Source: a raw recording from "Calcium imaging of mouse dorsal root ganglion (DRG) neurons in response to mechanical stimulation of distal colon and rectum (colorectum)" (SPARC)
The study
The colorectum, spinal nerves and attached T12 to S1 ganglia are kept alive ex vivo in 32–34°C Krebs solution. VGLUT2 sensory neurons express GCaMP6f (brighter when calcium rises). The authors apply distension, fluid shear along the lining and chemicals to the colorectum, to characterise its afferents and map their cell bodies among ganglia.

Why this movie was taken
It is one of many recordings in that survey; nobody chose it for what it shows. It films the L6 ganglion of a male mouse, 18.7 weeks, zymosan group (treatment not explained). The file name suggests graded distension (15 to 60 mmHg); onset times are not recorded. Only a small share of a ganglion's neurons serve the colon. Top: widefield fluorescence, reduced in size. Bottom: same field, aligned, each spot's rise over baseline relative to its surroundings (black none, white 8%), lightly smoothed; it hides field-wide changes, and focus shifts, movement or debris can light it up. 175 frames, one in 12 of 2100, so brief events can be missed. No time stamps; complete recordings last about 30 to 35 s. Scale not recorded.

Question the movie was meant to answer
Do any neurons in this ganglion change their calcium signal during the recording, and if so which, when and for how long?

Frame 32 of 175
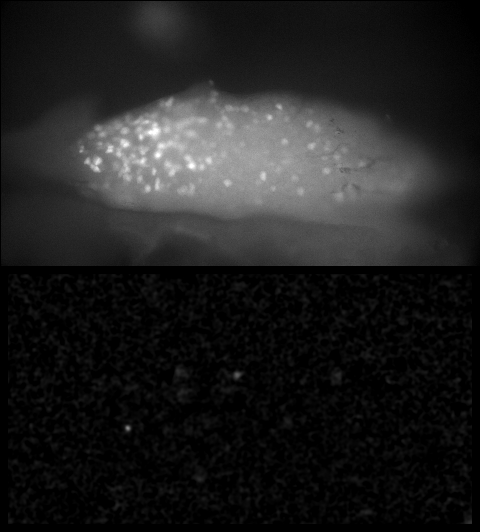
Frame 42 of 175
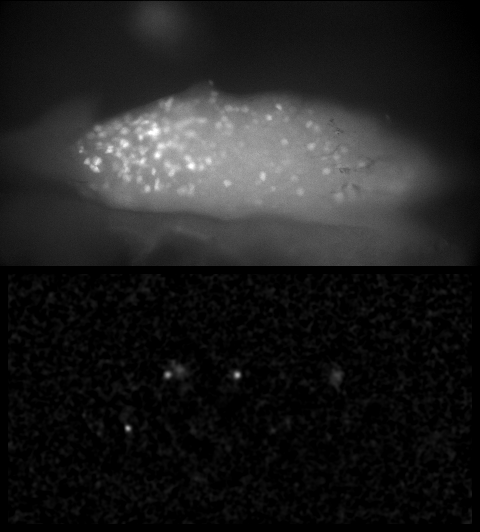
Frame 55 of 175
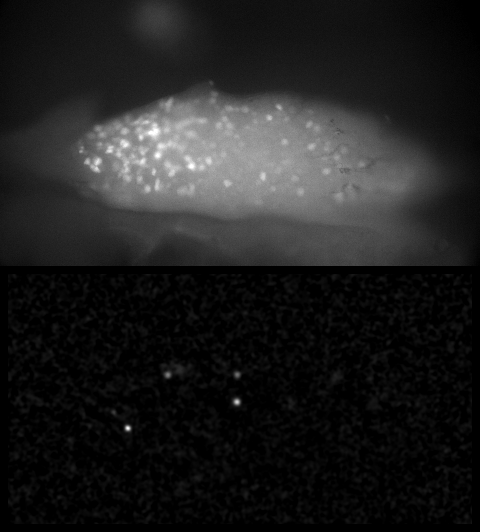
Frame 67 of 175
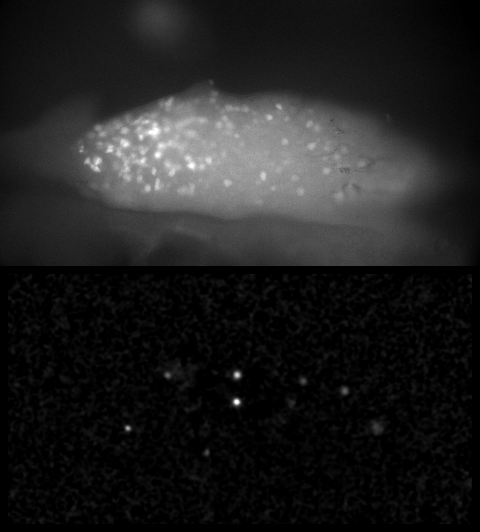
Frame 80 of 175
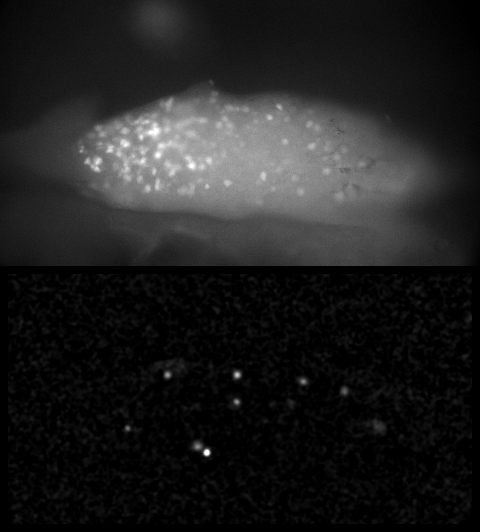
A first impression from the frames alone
The responding set appears to widen from round to round. Compact signals join in an order. The upper-edge neuron and, weakly, the soma between it and the sparse end appear in round 1. The compact sparse-end soma joins from round 2, the soma inward from the upper-edge neuron from round 3, and a soma on its dense-cluster side is clearest in round 4. If pressure rose with each round, this is what afferents with graded thresholds would produce, so one sweep may show population coding in a single ganglion. Several signals are weak, and growing tissue displacement could produce a similar trend.

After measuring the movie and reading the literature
Later gut stretches engage some extra sensory neurons
Over four gut stretches, probably of rising pressure, several nerve cells answered only the later ones, but others dropped out, an unselected count stayed flat, and only two of four late cells were late-only again in a second recording.

The strongest test went against a widening set. Searching every pixel peak, with no chosen cells, gives 6, 5, 6 and 6 step-locked spots in the four steps. What changes is mostly which neurons answer.

The upper-edge neuron marks steps starting near frames 31, 64, 96 and 129, matching the published 5-s steps of 15, 30, 45 and 60 mmHg. Ascending order is inferred from growing displacement in other movies and the largest displacement in step 4 here. No pressure is recorded, and no reversed order exists, so pressure cannot be separated from time.

Several late joiners are real. In 12 somata picked after viewing, 5, 4, 9 and 8 are called, against 0 of 200 resting somata. The neuron inward from the upper edge goes from 0.1 and 0.4% to 1.9 and 2.6%; the one on the dense-cluster side reaches 3.3% in step 4. The compact sparse-end neuron is much larger from step 2 (5.3 against 1.3%) but is already detectable in step 1. The trend has p=0.026 at corrected centres and 0.11 at my first, slightly misplaced ones; as the cells were selected, I do not treat it as confirmation. Two somata leave: one answers step 1 only, and one peaks in step 2 and is gone on average by step 4.

Processing could create part of the impression. In step 4 uncorrected movement lights up 37 positive and 33 negative peaks under rigid alignment; the display panel, aligned and locally normalised, is open to the same fault. Named somata survive non-rigid correction. Keeping one frame in 12 can miss brief events, so silence in a step is not proof of no firing.

In a second L6 sweep, a separate recording at another depth, counts are 3, 4, 0 and 4. Of four late joiners visible there, two are late-only again and two are called from step 2. The sparse-end neuron reverses, 5.0, 4.1, 1.7 and 1.9%. L1 and L5 each have one clear responder, in step 3 and not step 4. Thus the pattern did not clearly repeat in any of three other distension movies.

One soma (199) behaves like a high-threshold distension neuron: late in both sweeps and silent in both shear movies. I put threshold differences at about 60% as the main cause of the late joiners, and a clean ladder at 15%. History, ongoing activity and focus remain open. The nearest paper opened, PMC6513768, already classifies low- and high-threshold L6 afferents with these steps, so the finding is ordinary. What remains is unstable order in two somata, which is a lead, not a result.

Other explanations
1. Displacement or rotation growing with the step. Explains most weak step-4 speckle at both ends before correction (37 positive, 33 negative peaks). The named compact somata survive correction, and negative peaks fall to 0 in step 4. About 10% as cause of the named late joiners.
2. Time or history: sensitisation, fatigue, wind-up. Not excluded; 344b reversing and cells fading favour some role. About 30% as an important contributor.
3. Ongoing activity falling on a step. Shown for 114, 127, 197, 206 and the soma near (135,237), some of which enter the unselected count. Cell 260 switches on and stays on in the other sweep, so its single step-4 event may be ongoing activity. About 20% for single-step cells 260, 303, 346.
4. Colon contractions producing irregular bursts. Not testable.
5. Focus change between sweeps. Explains absent cells in Lyr2; less able to explain a reversed step order within one visible soma, unless focus also shifts with each step. Not excluded.
Rivals can act together, so figures need not sum to 100.

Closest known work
Nearest: PMC6513768 (opened, passages). 791 colorectal afferents, L6 including 34% low-threshold and 18.2% high-threshold muscular, with 15-60 mmHg steps. Same stimulus and indicator; it already implies more responders above 15 mmHg. It pools cells and I found no per-step count or repeat-sweep test. Left as new: only the sweep-to-sweep instability, in 2 somata (344b, 260).
PMC7991386 (opened, passages): same apparatus, 456 afferents sorted by class; same difference.
PMC6288476 (opened, passages): review of low- and high-threshold colorectal afferents.
PMC13254814 (opened, passages): bladder afferents that plateau, respond to noxious pressure, or (rarely) are constitutively active and inhibited by it. Other organ and method.
PMC3791392 (not opened, abstract excerpt only): stretch-activated firing of mouse rectal endings.

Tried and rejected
- Steady widening as a count: not supported by the unselected search, 6/5/6/6.
- First soma centres, about 2 pixels off: replaced.
- Lyr2_2d as the simultaneous second plane: not supported. Its step-4 motion comes about 4 frames later, and somata 168 and 197 are uncorrelated at lags up to 12 frames (first centres).
- Rigid alignment only: rejected for step 4.
- Pressure from whole-field shift in the main movie: not possible, the deposited stack looks already aligned.
- Slow cells 114 and 206 as step responders: left out of the 12.
- No repeated frames in three L6 movies.
- Null check in Lyr2: one or two of 211 presumed resting somata are called in step 4; one lies at (131,265) and may be a real cell.
- Shear movies cut at the same four windows also give some calls, 5/2/0/0 and 3/0/2/1 at z>6, so a call alone does not prove distension locking.
- Searches 6, 23-25, 28-30, 34 found no per-step recruitment count in one ganglion.

